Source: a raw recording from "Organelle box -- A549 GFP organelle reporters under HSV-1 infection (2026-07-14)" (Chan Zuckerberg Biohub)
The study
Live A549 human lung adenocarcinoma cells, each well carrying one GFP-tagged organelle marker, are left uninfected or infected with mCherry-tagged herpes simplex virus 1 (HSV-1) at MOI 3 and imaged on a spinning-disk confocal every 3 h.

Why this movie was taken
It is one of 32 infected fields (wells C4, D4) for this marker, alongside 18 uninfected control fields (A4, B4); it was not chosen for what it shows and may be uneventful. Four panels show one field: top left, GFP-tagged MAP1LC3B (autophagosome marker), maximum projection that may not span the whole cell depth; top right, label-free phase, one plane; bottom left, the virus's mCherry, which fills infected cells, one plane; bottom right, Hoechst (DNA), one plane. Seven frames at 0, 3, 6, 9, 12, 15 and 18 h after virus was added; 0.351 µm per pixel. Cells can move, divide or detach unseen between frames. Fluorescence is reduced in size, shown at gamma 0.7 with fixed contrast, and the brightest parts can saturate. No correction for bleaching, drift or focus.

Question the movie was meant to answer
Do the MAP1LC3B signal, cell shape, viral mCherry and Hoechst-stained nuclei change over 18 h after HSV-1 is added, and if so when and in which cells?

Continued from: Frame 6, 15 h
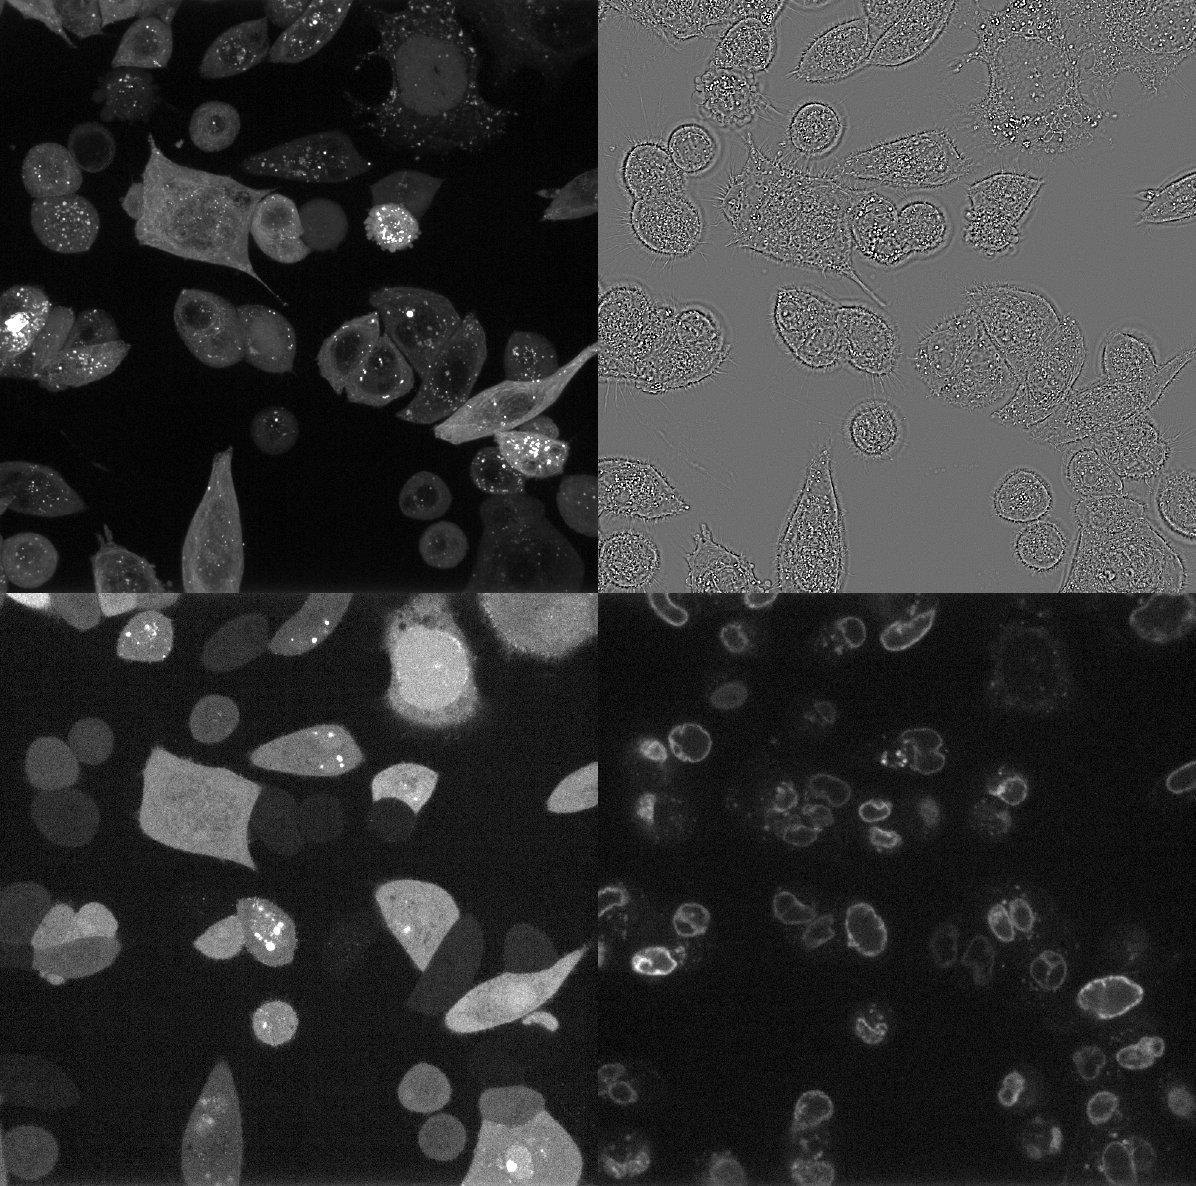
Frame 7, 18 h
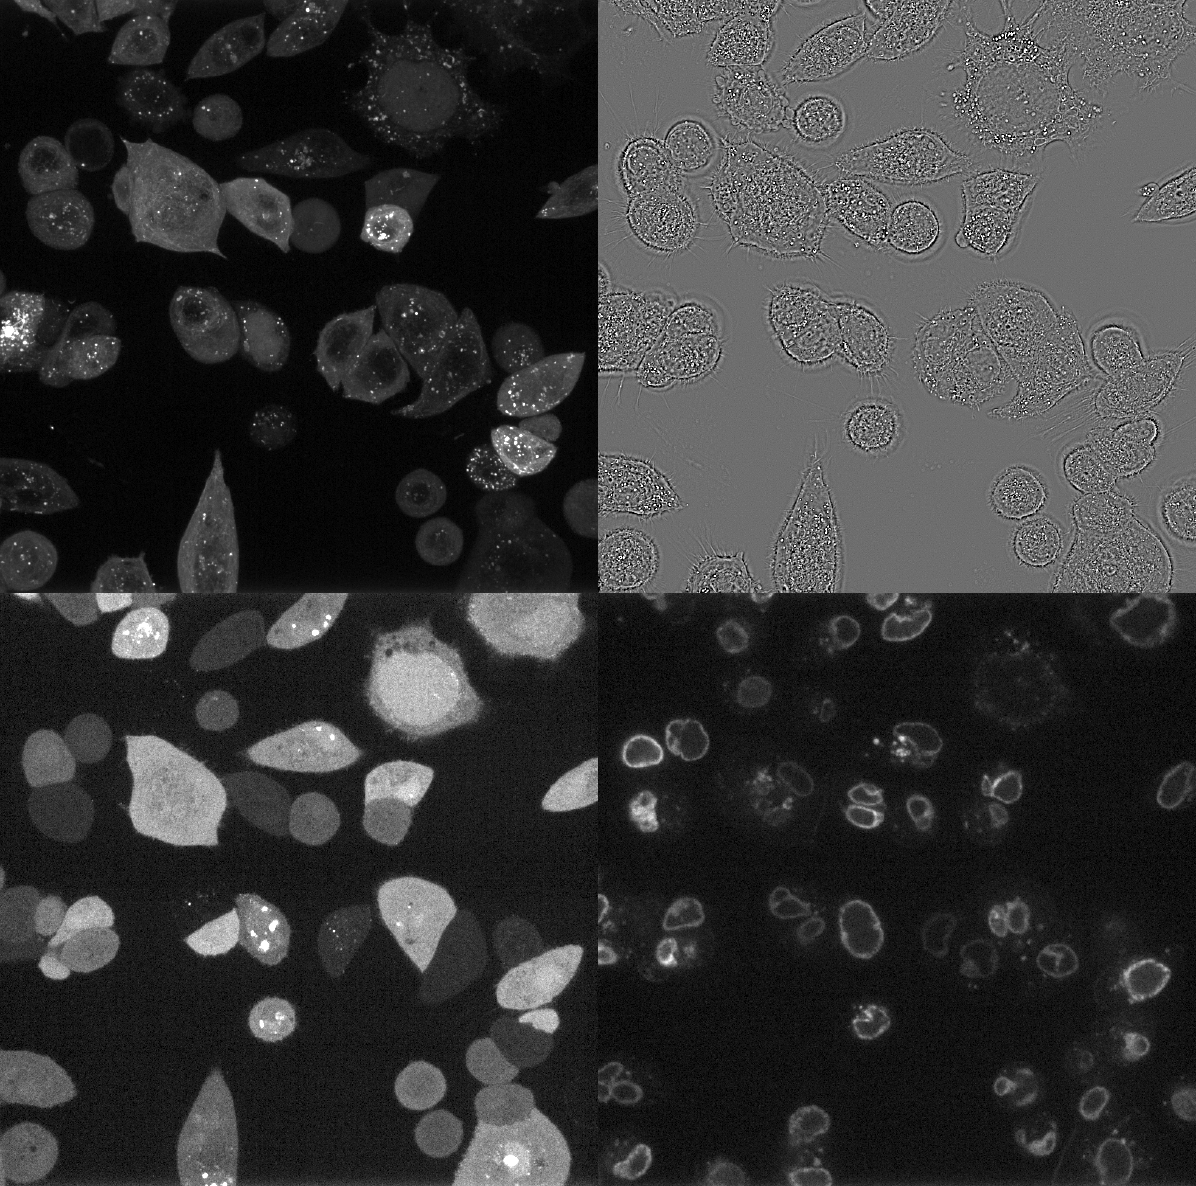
Viral expression is still advancing in the late cells, and those that filled with MAP1LC3B puncta before showing reporter keep them as it appears. The puncta-packed cell of the upper-right pair has gained clear mCherry and smoothed its surface. Its bright puncta are about as numerous but now clustered around the nucleus, and its haze has faded by about a quarter. That makes dying, which I suggested at 15 h, less likely; LC3 puncta may instead build up early in infection, through new formation or stalled clearance. The angular cell below the bright elongated one has also become weakly positive with its puncta intact, and the rounded cell touching it gained both mCherry and puncta.

Other cells break the 9 h pattern: the bright elongated cell pulled in its long process, lost its fibrous MAP1LC3B and roughly doubled its bright puncta despite strong mCherry, and the small isolated round cell now has scattered puncta over a fainter haze. Puncta formation and clearance probably balance differently in each cell.

The star-shaped cell also lost its long tail, whereas its weakly positive rounded neighbour spread into a spindle, so rounding can reverse. At the left, a compact, bright Hoechst nucleus now appears as a broad rim, consistent with chromatin displacement, although focus could contribute. Most cells remain attached, with no clear lysis by 18 h.

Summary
HSV-1 delivers its DNA to the nucleus, then uses the cell's machinery for viral gene expression and replication. These A549 cells began with no detectable mCherry, mostly textured nuclei, and MAP1LC3B divided between soluble haze and puncta. By 3 h the sheet was opening and some cells were rounding, with reporter barely emerging in two cells. About eight cells expressed mCherry at 6 h, some twenty-two at 9 h, about thirty at 12 h and all but about half a dozen at 15 h, with late cells still brightening at 18 h. Hoechst dimmed by 3 h, then shifted from filled and textured toward thin rims, crescents or fragments, widespread by 15 h. That probably reflects host chromatin displaced by viral replication compartments, as in other work (PMC6832731). Bright MAP1LC3B puncta became denser from 6 h, peaking near 12 h at about twice the starting density, partly because cells shrank. Strong expressers held fewer at 9–15 h, and individual cells gained, lost or kept puncta. Thus formation, clearance and loss of the protein probably balance differently from cell to cell. Most cells remained attached at 18 h, without clear lysis.

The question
Largely yes. mCherry appears faintly in two cells at 3 h, clearly in a minority by 6 h, and reaches most cells by 12–15 h. Hoechst dims by 3 h, with rims from 6 h and widespread rims and fragments at 15–18 h; nuclei in two uninfected fields stay filled. Shape changes from 3 h: cell cover falls from 71 to 38% over 18 h, while uninfected cells spread to 80–91%. Still, some cells rounded before detectable mCherry, others stayed spread while positive, and one respread by 18 h. MAP1LC3B puncta brighten and crowd from 6 h in infected fields but thin out in uninfected ones; after that, single cells follow no shared course. The uninfected comparison ties these changes to infection but not to a viral protein or autophagy step, and 3 h gaps hide events and blur cell identities.

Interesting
1. Several cells filled with MAP1LC3B puncta while mCherry was absent or barely detectable, including the lower cell of the upper-right pair and the angular cell at 15 h, and a rounded cell at the left at 12 h. Reporter then rose and many puncta remained. This could be an autophagic response, or stalled clearance, early in infection. Confidence is low to moderate, since few cells show it. Imaging every 10 minutes, with and without bafilomycin, would test it.

2. In two early expressers, the large flat cell by 12 h and the teardrop-shaped cell by 15 h, the nucleus went from darker than the cytoplasm in MAP1LC3B to brighter, and stayed so at 18 h. Nuclear signal itself rose, so cytoplasmic thinning is not enough. Soluble LC3 may enter or be retained, or the envelope may leak. Confidence in the shift is moderate, in its cause low: another HSV-1 study found no LC3B in infected nuclear fractions, though at 6 h in another cell type (PMC12294389). Confocal stacks and a GFP-only control would separate these.

3. Large mCherry puncta persist in a subset of cells, including the teardrop-shaped cell from 6 h. They precede most of the diffuse reporter in the spindle cell and the upper cell of the upper-right pair at 9 h, and rarely match MAP1LC3B puncta. Uninfected fields have none, so autofluorescence is unlikely. They could be lysosomal reporter, material taken up from neighbours or aggregates. Their presence is clear, their identity uncertain; LAMP1 labelling and uninfected mCherry-expressing cells would help.

